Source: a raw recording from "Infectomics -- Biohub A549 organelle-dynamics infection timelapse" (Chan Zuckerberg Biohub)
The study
Live A549 human lung adenocarcinoma cells carrying a fluorescent organelle reporter are imaged over time on Mantis, a combined label-free and light-sheet fluorescence microscope. The collection was made to follow organelles under three conditions: uninfected, Zika virus (MOI 5) and dengue virus (MOI 5).

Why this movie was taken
It is one of 12 dengue fields with this marker (wells B2 and C4); fields in one well may overlap and are not independent replicates. Nobody chose it for what it shows. Top panel: SEC61B, endoplasmic reticulum (green). A viral sensor (magenta) is listed, but this well shows only background there, so its cells appear to lack it; no channel reports which cells are infected. Bottom panel: label-free phase, one plane of the same field. 0.170 µm per pixel; 50 frames, 30 min apart, from 4 to 28.5 h after infection (taking the archive's 'hours post perturbation' as the first frame). Fluorescence is a projection that may not span the whole cell depth, shown at gamma 0.7 with fixed contrast; the brightest parts can saturate. Bleaching, drift and focus are uncorrected.

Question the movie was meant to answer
Do the endoplasmic reticulum signal and the cells' appearance change over this period after dengue virus is added, and if so, how and when?

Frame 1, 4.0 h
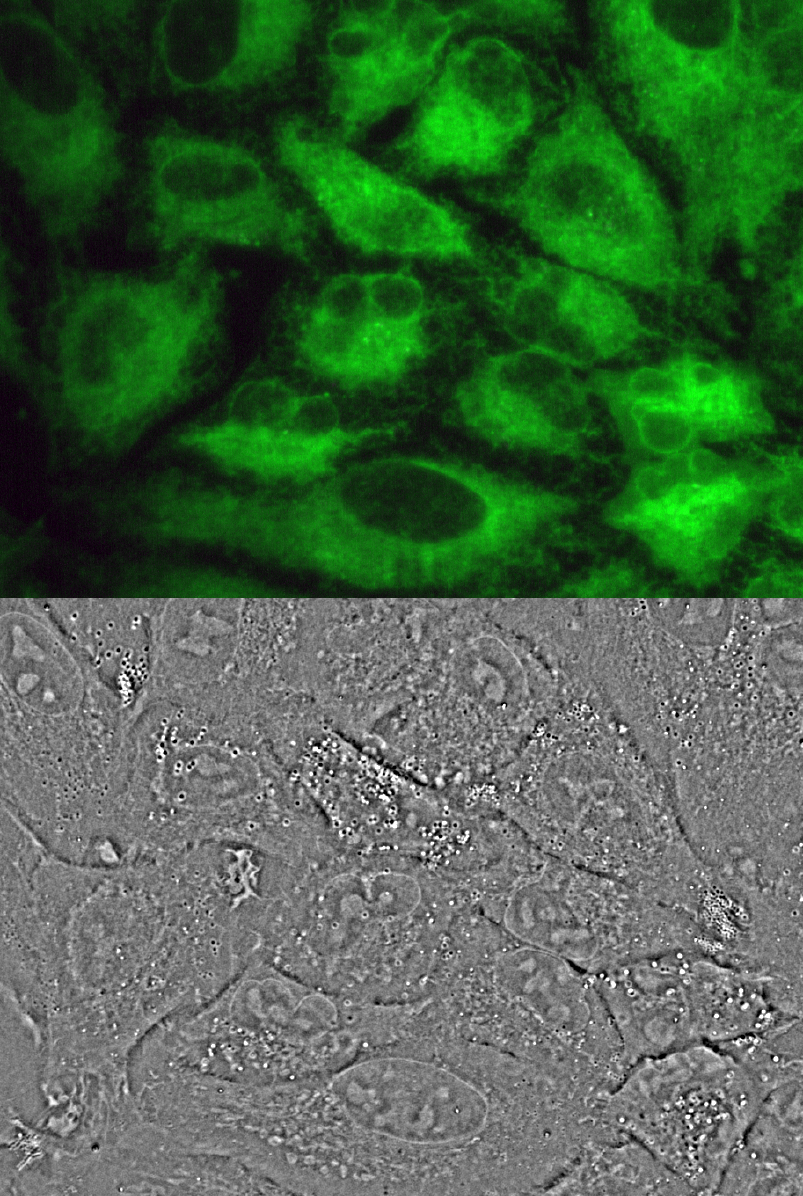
These A549 lung epithelial cells carry tagged SEC61B, a subunit of the translocon through which ribosomes feed new secretory and membrane proteins into the endoplasmic reticulum (ER). The marker therefore maps ER membrane, including the nuclear envelope continuous with it. Dengue virus depends on this membrane: in other work its RNA genome is translated there as one polyprotein, and viral proteins then fold the ER into invaginated vesicles where RNA is copied and next to which virions bud. The movie asks whether that takeover becomes visible. At 4 h, entry and first translation are probably under way, but extensive remodelling would be early, and nothing here shows which cells are infected.

For now the cells form a spread, nearly continuous layer with an apparently intact ER. SEC61B is dense beside the nuclei, thins into a lacy peripheral network and rims dark nuclei, whose nucleoli are clear in phase. Several cells have lobed or multiple nuclear profiles, so these predate any late viral effect. SEC61B intensity varies between cells, probably through expression and thickness; the two brightest are compact and rich in refractile granules, possibly lipid droplets or vesicles. This existing variety is the baseline, so one bright or granular cell cannot be read as infected.

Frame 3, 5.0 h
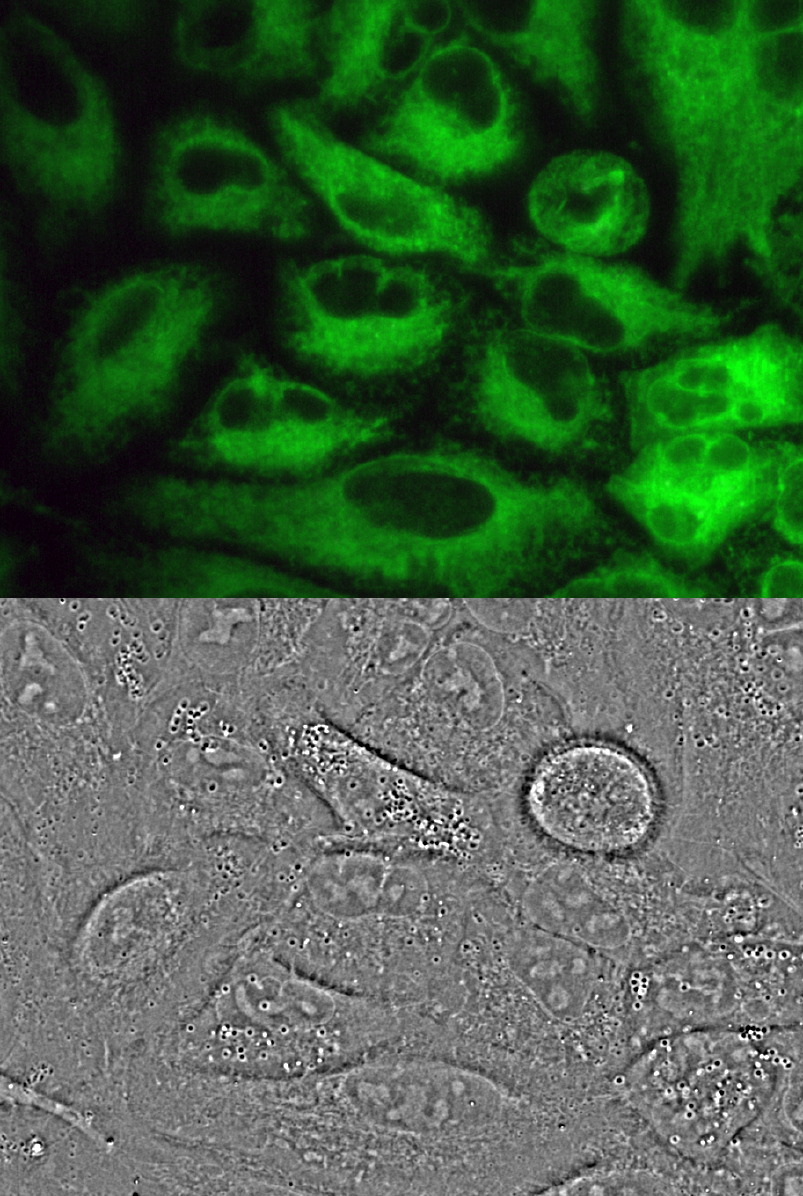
One cell is probably entering mitosis. At 4.5 h it was still spread and polygonal with a dark nuclear profile; by 5.0 h it has pulled in its edges and become a smooth, refractile sphere in phase. SEC61B no longer outlines an ordinary interphase nucleus. ER membrane instead fills the outer cytoplasm and forms a dense curved band beside an irregular central dark region, probably where condensed chromosomes and spindle exclude it. In other dividing cells, cortical actomyosin and osmotic swelling drive rounding while the nuclear envelope retracts into the ER. The smooth outline without blebs argues against apoptosis, but only division into two daughters would settle it.

The other cells stay spread with continuous ER. Their nuclear rims sharpen and peripheral lace fades together across the field, which suggests a shift in focus rather than ER remodelling. No dengue-specific change is evident yet; the rounding alone does not indicate infection.

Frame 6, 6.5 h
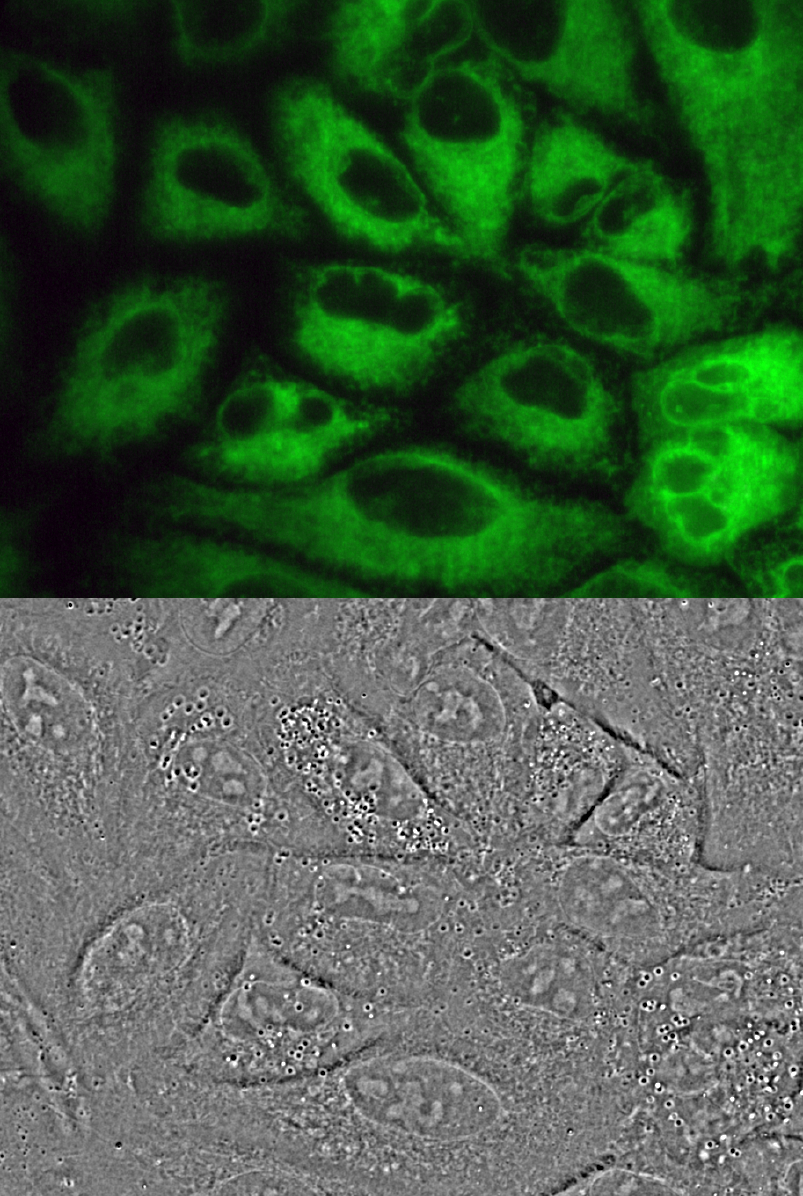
The rounded cell has completed division, confirming mitosis rather than death. By 5.5 h two smooth, still-round daughters lie side by side, so anaphase and cleavage took no more than about 30 min. Each received a share of the SEC61B-labelled ER, wrapped around a small dark centre that is probably compact chromatin. By 6.0 h the daughters flatten against each other and their dark nuclear profiles enlarge. By 6.5 h they are angular and spreading, with thin SEC61B rims around irregular nuclei and internal structure returning in phase. This fits nuclear envelope reassembly from ER membrane, followed by chromatin decondensation and import-driven nuclear growth. Most of the ER now lies on the sides away from the shared border.

The granule-rich, narrow cell nearby also broadens while keeping its granules. Elsewhere the ER stays continuous around the nuclei, without new aggregates or collapse. Mitotic exit and ER inheritance therefore work in this cell, but its infection status is unknown, and dengue-specific remodelling is still not evident.

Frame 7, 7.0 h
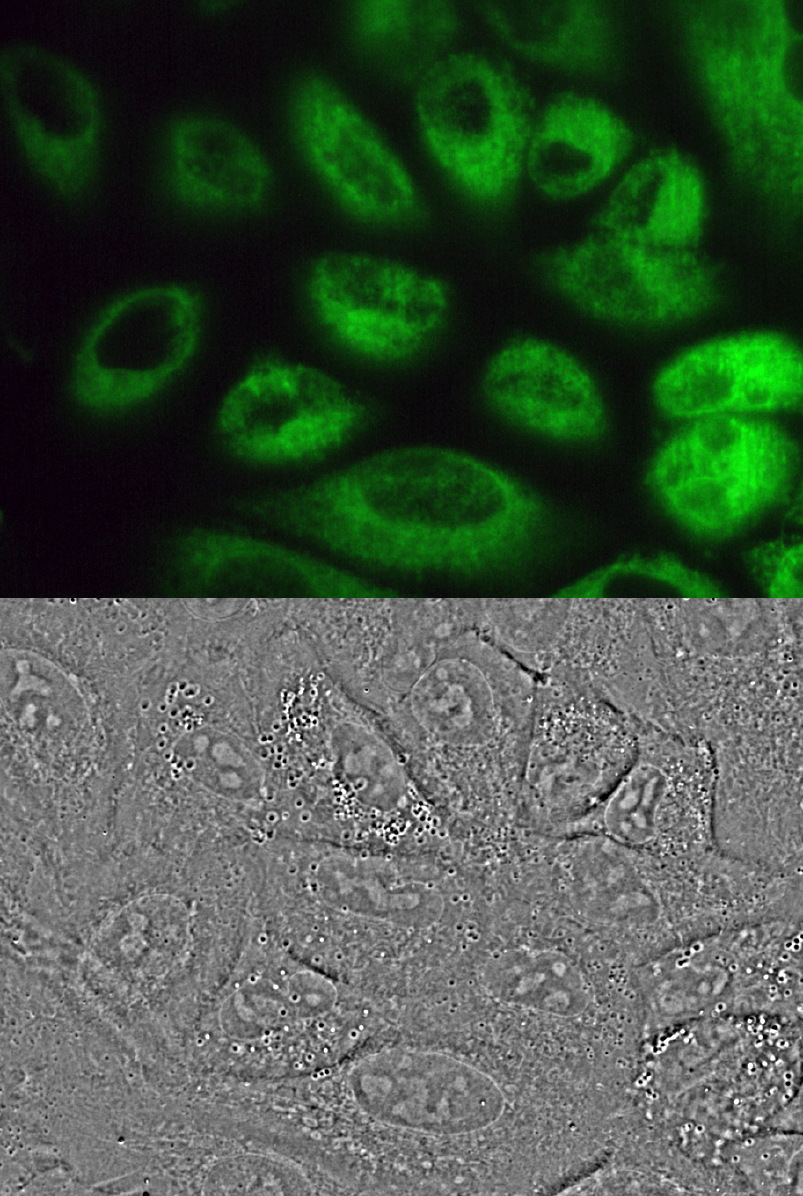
The cells have probably not withdrawn their ER, although it appears to have contracted around the nuclei. Across the whole field at once, SEC61B loses its peripheral lace and now veils many nuclei that were dark at 6.5 h, while phase shows the same cells still spread, with intact nuclear outlines and nucleoli. A fluorescence plane shifted upward, capturing ER draped over the nuclei and missing the thin periphery, explains this better than synchronous collapse. The dimmer signal therefore cannot be read as ER loss or a dengue effect.

The real progress is in the two daughters, which continue into interphase. They remain side by side with ER around their nuclei, and one now shows well-defined nucleoli in phase, consistent with ribosomal RNA synthesis resuming after mitosis. The bright, granule-rich pair shows a darker shared border and stronger phase relief in its lower cell, perhaps because that cell is thickening; later frames must show whether this is early rounding.

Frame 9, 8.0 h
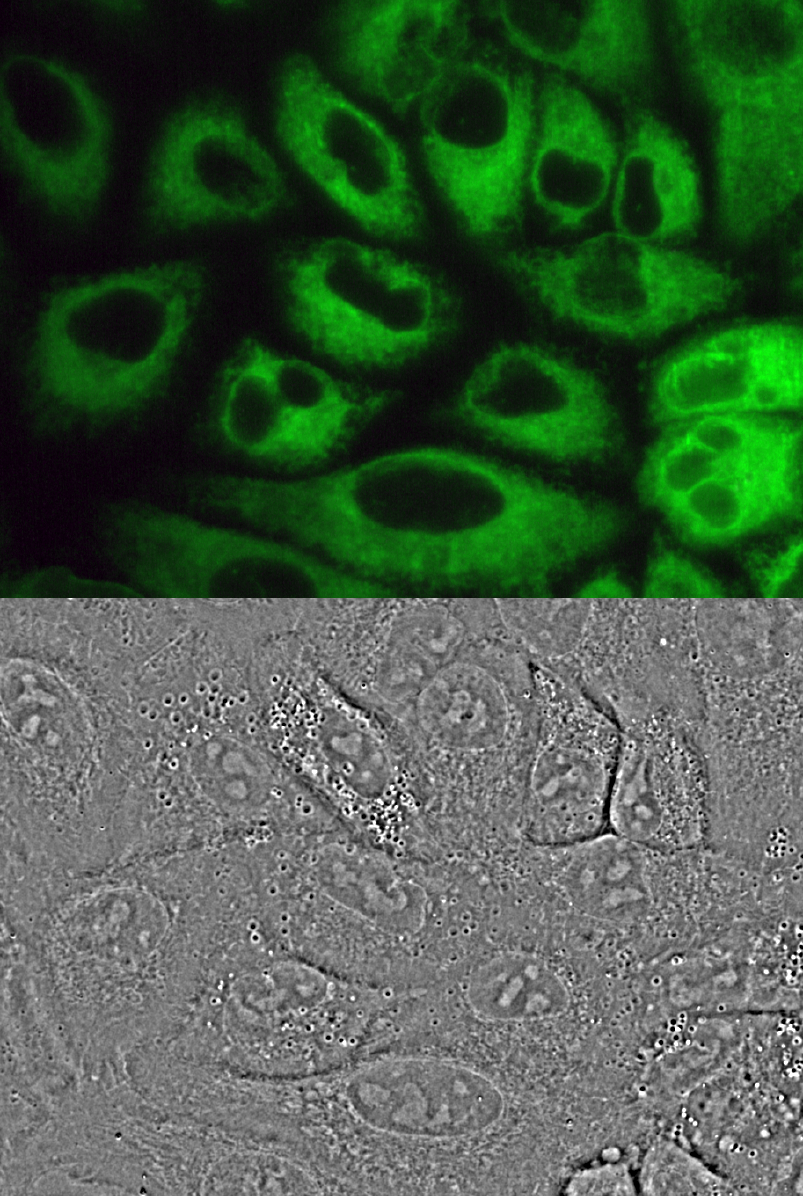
The ER was not withdrawn: SEC61B again spreads from the nuclear rims into peripheral lace in most cells at once, and the nuclei reopen as dark, rimmed spaces. Recovery within an hour supports the focus explanation for the apparent contraction at 7.0 h, so the regained signal is not ER growth either.

Another cell, cut by the lower border, has probably divided. It is a smooth, refractile sphere at 7.5 h, and two rounded bodies lie side by side in its place at 8.0 h, each with some SEC61B signal; the timing resembles the earlier division. Meanwhile the earlier daughters look like interphase cells, with continuous nuclear rims, clear nucleoli in both and a sharp shared border.

The lower cell of the bright pair does not round up, so its phase relief was not early mitosis. Its three rimmed nuclear profiles fit a multilobed or multinucleate cell. Dengue-specific ER remodelling is still not evident.

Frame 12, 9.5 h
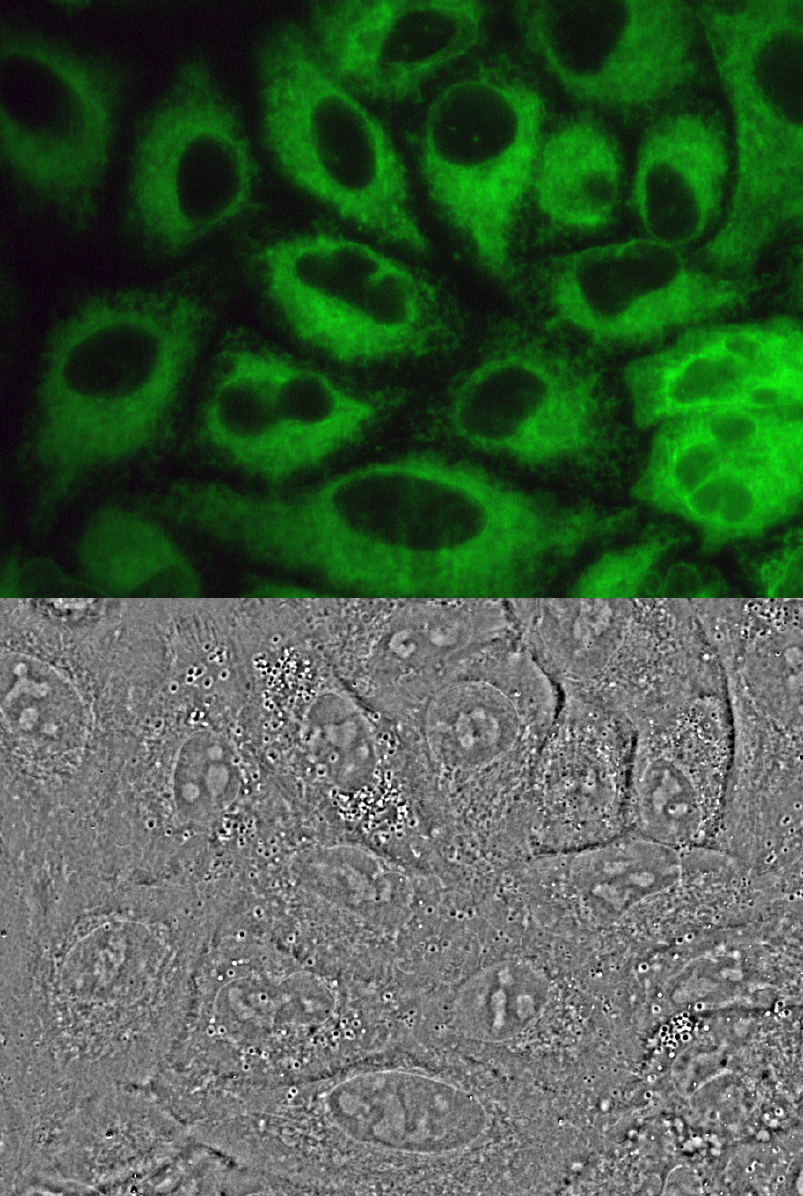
The cells' ER reaches much further than the bright perinuclear mass suggests. By 9.0 h SEC61B resolves a fine tubular network across apparently empty spaces between cells, which phase shows are covered by flat cytoplasm. The network emerges in many cells together, then partly fades by 9.5 h, so a lower focal plane exposing existing tubules is likelier than new ER growth or viral remodelling.

One change is not shared. In the left sister of the earlier division, ER progressively covers the nucleus until only a small dark area remains, while its sibling keeps an open, now oval nucleus. The covered nucleus has probably risen or tilted over ER beneath it; phase still shows a spread cell, without rounding. In the elongated granular cell, granules gather into tighter clusters at the two nuclear poles, perhaps by microtubule transport, while its outline softens as if flattening. The rounded pair at the lower border also loses its refractility, consistent with post-mitotic spreading. No dengue-specific pattern stands out.

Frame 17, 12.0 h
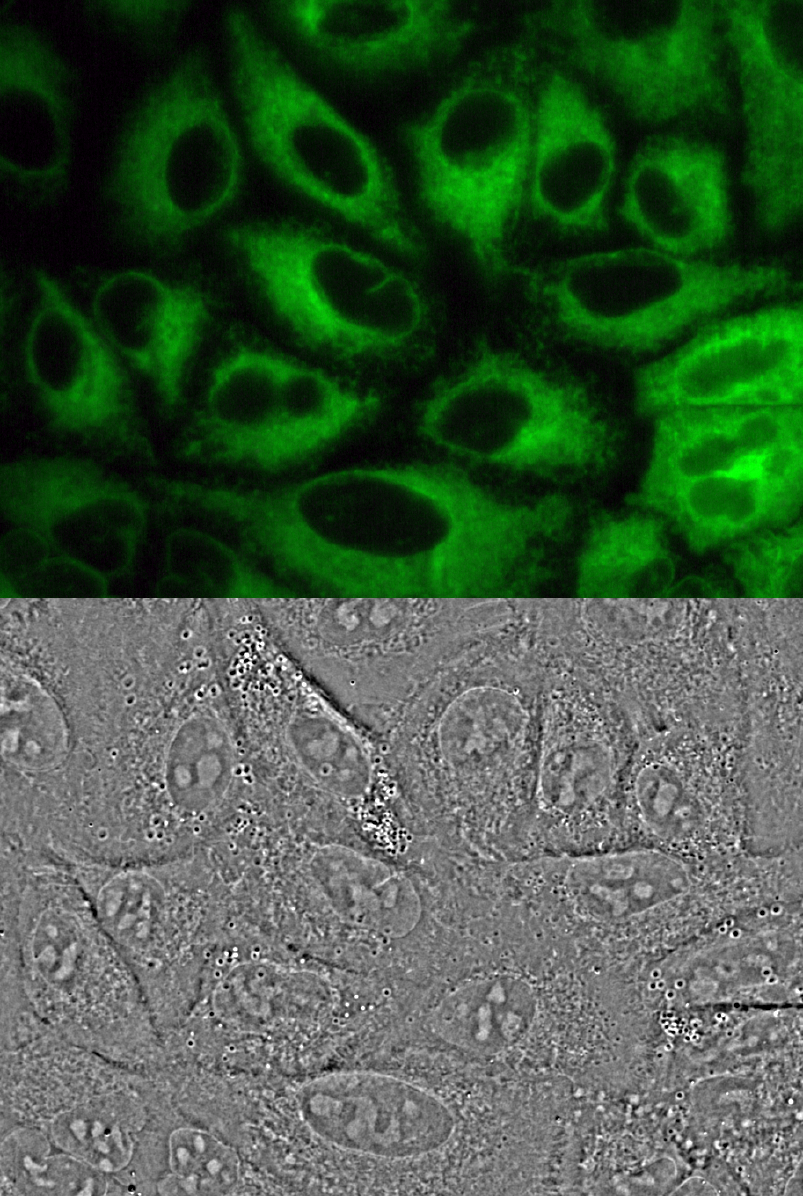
A third cell, to the left of the double-lobed one, completes mitosis. At 10.0 h its edges retract, its nucleoli vanish and SEC61B enters a now ragged nuclear space, leaving a dark ring that is probably condensed chromosomes in prometaphase. Two refractile daughters follow by 10.5 h, flatten by 11.0 h, and by 12.0 h have smooth nuclear rims, nucleoli and a taut shared border. Nuclear envelope and ER thus still disassemble and rebuild within about two hours, though infection status remains unknown.

The older daughter whose nucleus was covered by ER regains an open, rimmed nucleus, while its sister's is briefly veiled; this supports nuclear tilting or vertical movement over lasting ER change. In the central lobed nucleus, a SEC61B-positive line persists from 10.0 h, probably a nuclear envelope fold. The granular cell narrows again with a steep edge, so its earlier flattening did not last. A bright ER patch between nuclear lobes in the lower bright cell appears only at 12.0 h and needs confirmation before suggesting remodelling.

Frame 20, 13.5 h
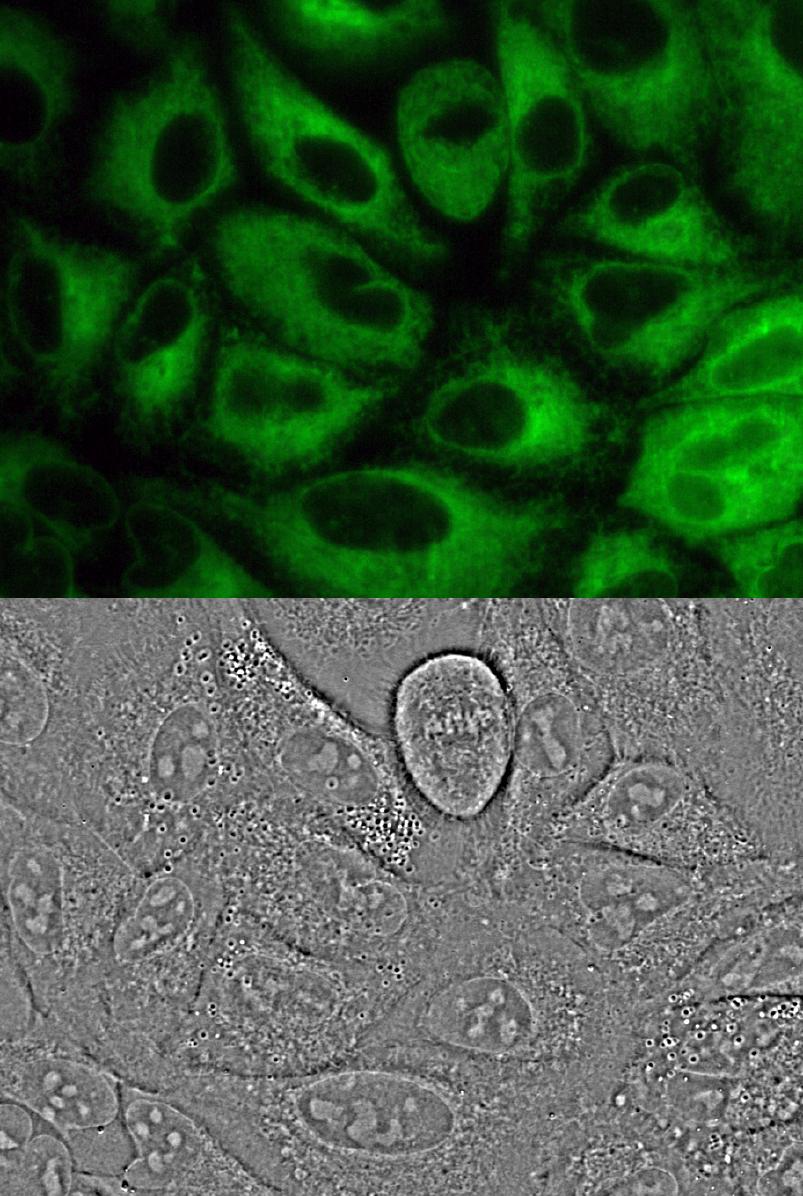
A fourth cell, above the central field, enters mitosis. Its nucleoli fade from 12.5 h, and by 13.0 h the nucleus is indistinct and partly veiled by ER, though the cell remains spread. By 13.5 h it has rounded and aligned its chromosomes into a transverse band in phase, which fits a metaphase plate. SEC61B fills the surrounding cytoplasm but is excluded from this band, as expected once the nuclear envelope has merged into the ER. Fine radial fringes are probably retraction fibres, and its right-hand neighbour lengthens alongside it.

The ER patch in the lower bright cell is gone by 12.5 h, so it does not support lasting remodelling. That cell's clustered granules instead scatter by 13.5 h, perhaps by transport or cell spreading. The nuclear envelope fold in the central cell persists, and the nucleus to its right becomes indented. A small ring-like ER structure beside the nucleus of the upper-right cell, seen at 13.0 and 13.5 h, deserves following, but cannot be called viral.

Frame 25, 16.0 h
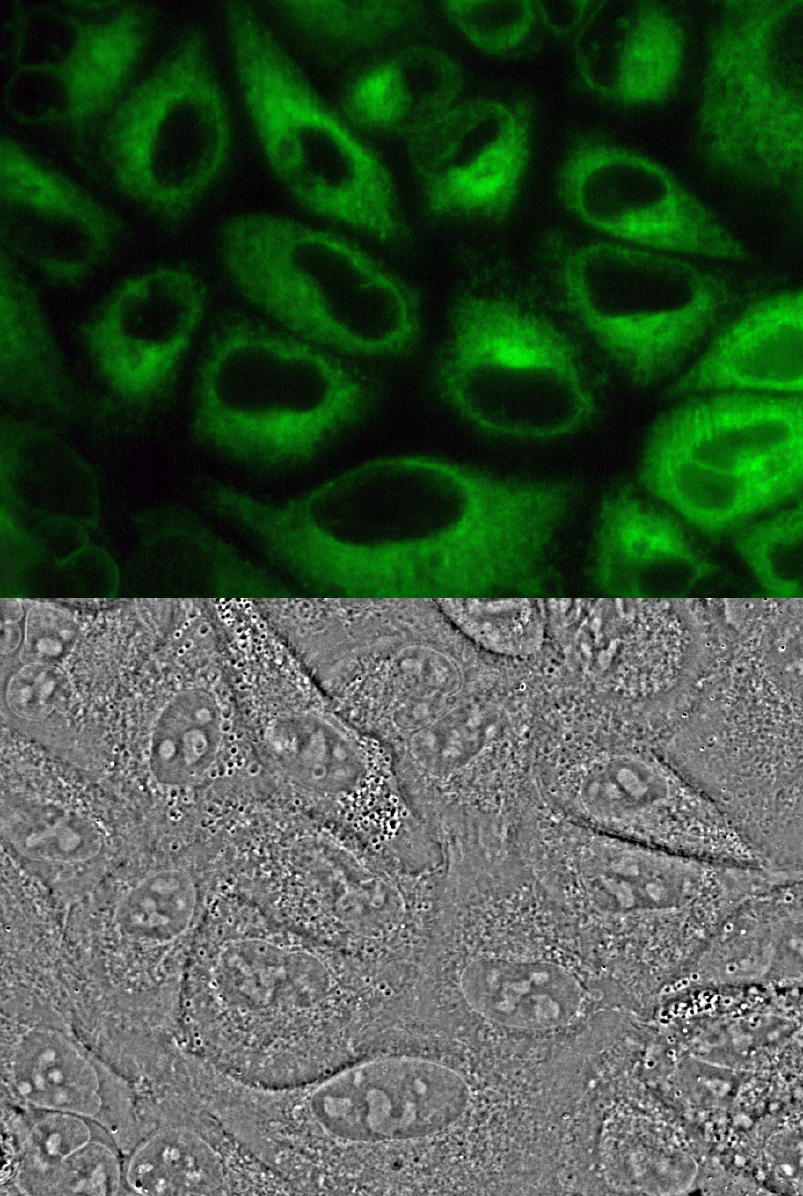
The fourth cell completes division, and its daughters rebuild ER around reforming nuclei. They have separated by 14.0 h with small, SEC61B-rimmed dark nuclei; by 16.0 h the nuclei are larger with nucleoli. A rounded cell at the left edge at 14.5 h is followed by paired small nuclei, so it probably divided too. Another, at the upper right, rounds by 15.0 h and respreads by 16.0 h, perhaps leaving a sister outside the field.

Several cells now also gather ER beside the nucleus. Right of centre, the juxtanuclear mass swings from the nucleus's side to its upper edge and becomes more compact; both new daughters and the respreading cell carry dense caps. Bright, compact patches rise to about 1.8% of the ER area, from 0.3 to 0.4% before 12 h, while uninfected fields of the same experiment stay near 0.1 to 0.5% although their cells also divide. Flaviviruses, dengue included, concentrate ER beside the nucleus for replication, for Zika rising from 16 h (PMC10754076), so early viral remodelling is plausible; nuclear rotation or centrosome repositioning could add to it.

The central nuclear fold shortens, showing it was not permanent. Sharper nuclear rims and fading lace across spread cells again suggest a focus shift.

